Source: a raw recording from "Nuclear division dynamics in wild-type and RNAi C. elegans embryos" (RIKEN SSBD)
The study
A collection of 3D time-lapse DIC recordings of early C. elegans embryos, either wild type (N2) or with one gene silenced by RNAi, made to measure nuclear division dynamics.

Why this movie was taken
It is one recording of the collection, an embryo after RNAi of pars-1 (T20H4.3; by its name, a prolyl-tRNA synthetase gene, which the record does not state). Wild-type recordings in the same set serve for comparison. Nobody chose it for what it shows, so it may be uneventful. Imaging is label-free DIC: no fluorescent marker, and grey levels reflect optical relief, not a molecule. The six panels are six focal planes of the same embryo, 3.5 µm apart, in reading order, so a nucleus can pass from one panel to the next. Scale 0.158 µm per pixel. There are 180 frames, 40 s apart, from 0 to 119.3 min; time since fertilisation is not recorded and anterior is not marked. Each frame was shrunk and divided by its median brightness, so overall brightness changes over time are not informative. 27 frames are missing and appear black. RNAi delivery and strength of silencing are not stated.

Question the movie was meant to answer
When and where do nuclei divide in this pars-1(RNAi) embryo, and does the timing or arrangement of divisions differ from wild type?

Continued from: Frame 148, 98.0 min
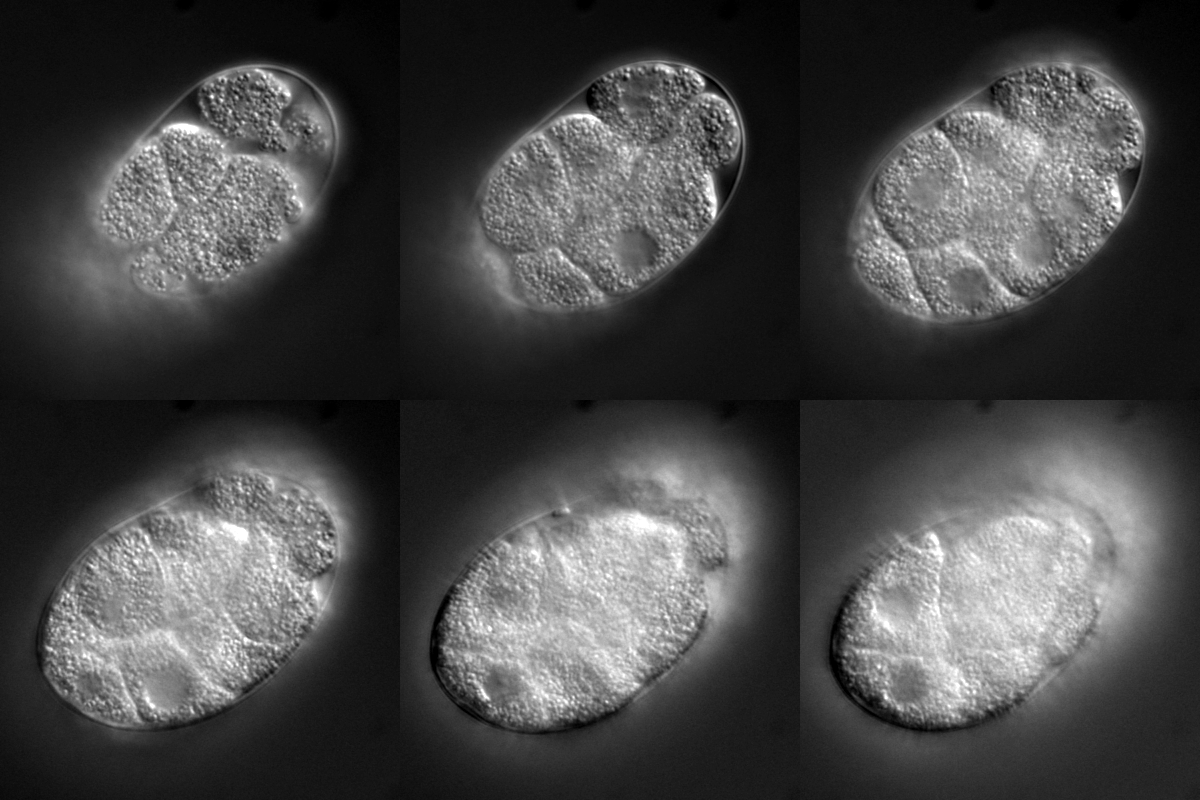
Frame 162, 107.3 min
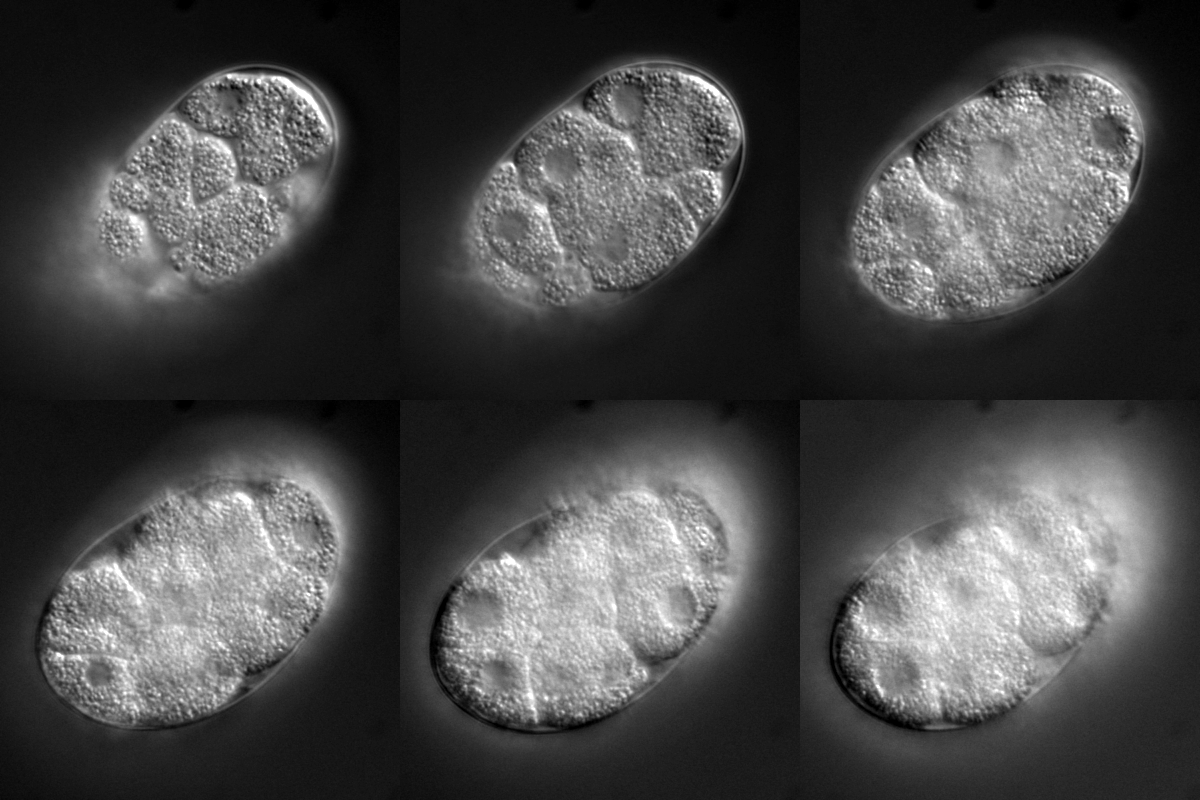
The AB lineage has completed its third round of divisions, probably giving eight AB cells and a 12-cell embryo, and MS and E are now entering mitosis. Probable ABp's daughters still lack a clear furrow at 99.3 min, but by 102.0 min a deep dorsal cleft divides their territory across several planes. This supports their lag behind ABa's daughters, though not every inner boundary is resolved. Nuclei re-form on both sides of the cleft and in the anterior cells. The anterior daughters spread to refill the space beneath the shell, as relaxing postmitotic cortices allow.

MS and E still have nuclei at 105.3 min, but by 107.3 both have shrunk to small, vague patches, suggesting near-synchronous envelope breakdown. C and P3 remain in interphase. The order still matches wild type, but roughly 33–35 minutes separate EMS's breakdown from that of MS and E, extending the prolonged-cycle pattern beyond AB. Limited translation could explain this; temperature remains uncontrolled.

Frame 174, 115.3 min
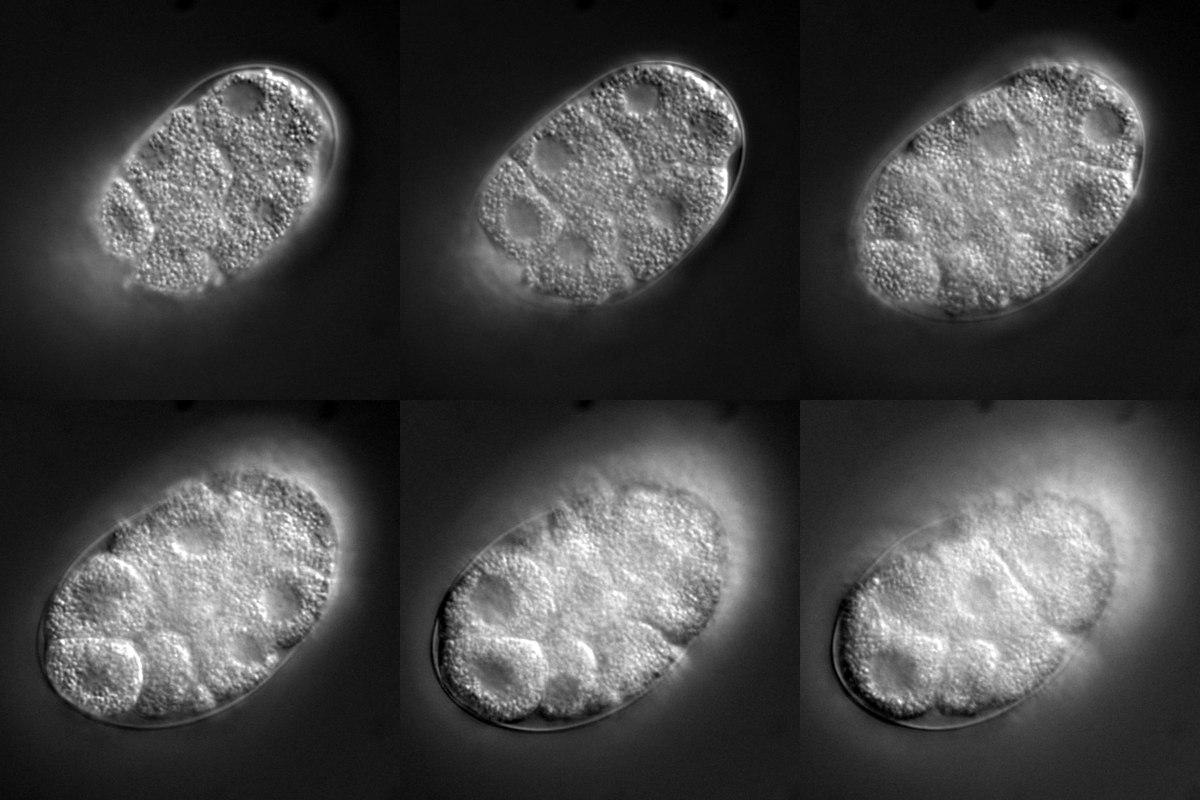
MS and E have completed mitosis, probably bringing the embryo to 14 cells, while C and P3 remain in interphase. By 110.0 min new clefts cut their territory: a domed cell stands free beside P3 in deeper planes, and rounded cells separate in the shallowest. This comes about three to four minutes after the probable envelope breakdown, so mitosis is still brisk. Nuclei re-form by 111–112 min and are distinct by 115.3, but I cannot confidently pair all the sisters or judge their division axes.

P3 rounds up and separates more sharply from its neighbours, perhaps through premitotic tension or simply because the new cells reshape its contacts. Its nucleus, like C's, is still intact about 36 minutes after P2's breakdown, extending the long-cycle pattern to P2's daughters.

The AB cells flatten together at the shallow surface as their nuclei enlarge into sharp discs. None has visibly entered mitosis about 21 minutes after the earliest previous breakdown, too soon to call another lengthening. No E daughter is clearly moving inward.

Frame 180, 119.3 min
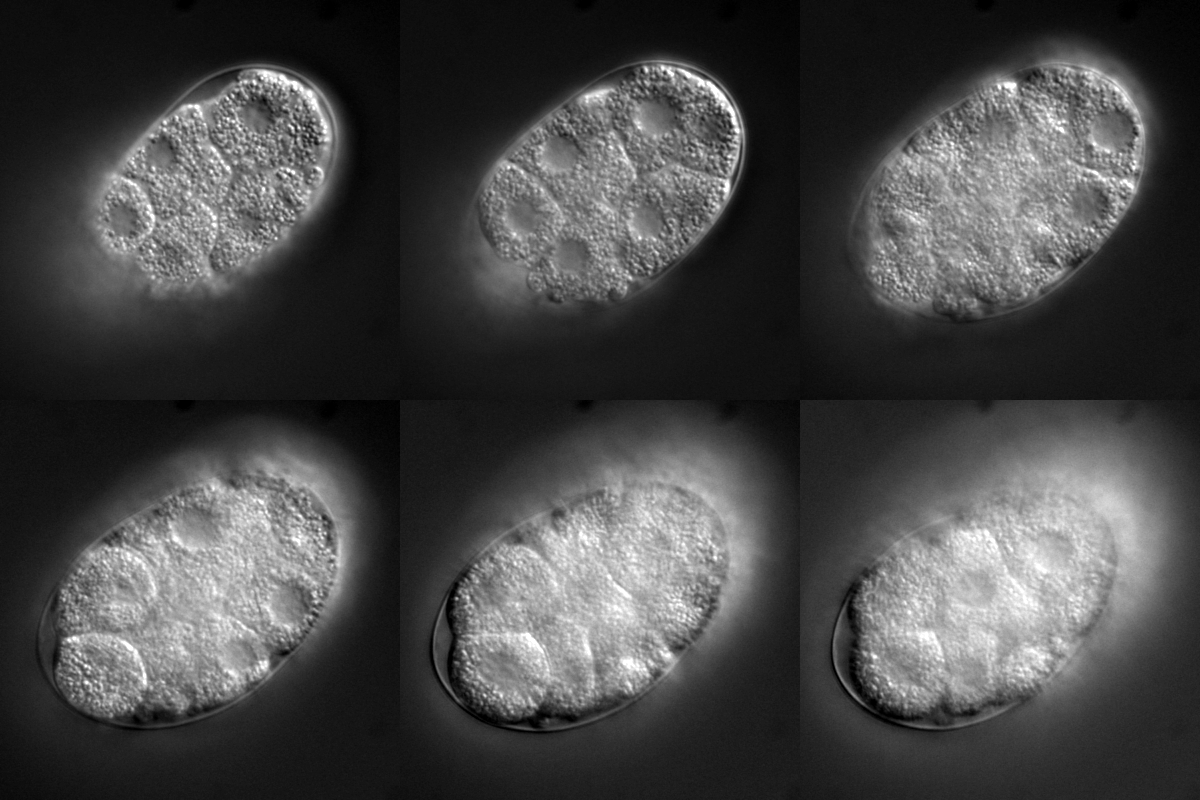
The posterior and AB cells are probably preparing for mitosis, but the recording ends before another division appears. C and P3 round up and pull away from the posterior shell, opening a gap in deeper planes from about 117 min. This supports premitotic tension for P3 rather than mere reshaping. C's nucleus loses its sharp outline, perhaps near envelope breakdown or moving out of focus, whereas P3's still forms a pale disc about 40 minutes after P2's breakdown.

The cell beside P3 does the opposite, spreading from a dome into a longer contact as its postmitotic cortex probably relaxes. AB cells keep large, sharp nuclei about 25 minutes after their earliest previous breakdown, yet boundaries sharpen and surface clefts open, as expected of early rounding. Small lobes on the ventral surface may be blebs.

The embryo thus ends at probably 14 cells, with wild-type-like order. The third AB round furrowed 79 minutes after first cleavage, against about 40–43 in two wild-type recordings of this set, while mitoses stayed nearly as short as theirs. Impaired translation is plausible, but only temperature-matched controls could separate it from a difference between sessions.

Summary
The early embryo divides a large egg on maternal supplies, with its cycle clocks differing by lineage. In the zygote, a pseudocleavage furrow relaxed by 8.7 min as the pronuclei met. The joined pair reached mid-embryo by 12.7 min, and their envelopes probably broke down soon after. Cytokinesis began at 18.0 min, giving a larger AB and a smaller P1. AB furrowed at 42.0 min and P1 at 47.3 min, and the four cells packed into a near-normal rhombus by about 51 min. Nuclei then enlarged through a long interphase. ABa entered mitosis near 63 min, followed by ABp, EMS (about 72) and P2 (about 79), probably giving eight cells. AB granddaughters entered mitosis at about 93–98 min, and MS and E near 106. The recording ends at 119.3 min with probably 14 cells, and C and P3 rounding but undivided. Cells rounded before mitosis and spread afterward, as changing cortical tension would predict.

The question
The movie shows when most nuclei divide and roughly where: AB near 38–39 min, P1 near 44, ABa near 63 and its daughters from about 93. The AB-first order and the four- and eight-cell arrangements look wild type or close to it (60.0 and 92.0 min). Timing does not. First furrow to AB furrow takes 24 minutes, against about 13–14 in two wild-type recordings of this set. AB's breakdown to ABa's takes 25, against 13–15 in four, and the next AB cycle takes 30, against about 14 in two. This embryo is therefore slow by roughly 1.6- to 2-fold. It is one embryo, filmed in a different session without a stated temperature or measure of silencing, so I cannot attribute the slowing to PARS-1 loss. Some inner boundaries, sister pairs and division axes are unresolved.

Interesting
1. Interphase absorbs most of the delay. From the last sharp nucleus to the furrow takes about four to five minutes, only about a minute longer than in wild-type recordings, while cycles gain ten minutes or more. Wild-type embryos keep the mitotic fraction of the first cycle constant across temperatures [PMC4415524], so cooling alone fits poorly. Limited translation may slow S phase or cyclin accumulation. Confidence is moderate. Temperature-matched embryos carrying histone, PCNA and cyclin B reporters, with a PARS-1 rescue, would test this.

2. Lineage asynchrony is exaggerated: P1 trails AB by about five minutes, against two to three in wild-type recordings, and EMS trails ABa by about nine, against two to three. The EMS lag grows more than the cycle does. Posterior cells may be more sensitive to limited regulators or replication stress, which delays P1 more than AB in other work [PMC5058509]; cyclin B3 is also lower in P1 than in AB [PMC7255879]. Confidence is moderate, from one embryo. Comparing lag as a fraction of cycle length, with and without *chk-1* co-depletion, would separate these explanations.

3. P1 divided obliquely, about 50° from the long axis in projection, with both forming daughters facing AB's (47.3 min), yet the embryo reached a near-normal rhombus. Incomplete rotation or crowding by AB's late-dividing daughters could tilt the spindle, and shell packing may correct it. Confidence is low because the embryo is tilted. Tubulin and membrane markers in several embryos, with and without eggshells, would test this.

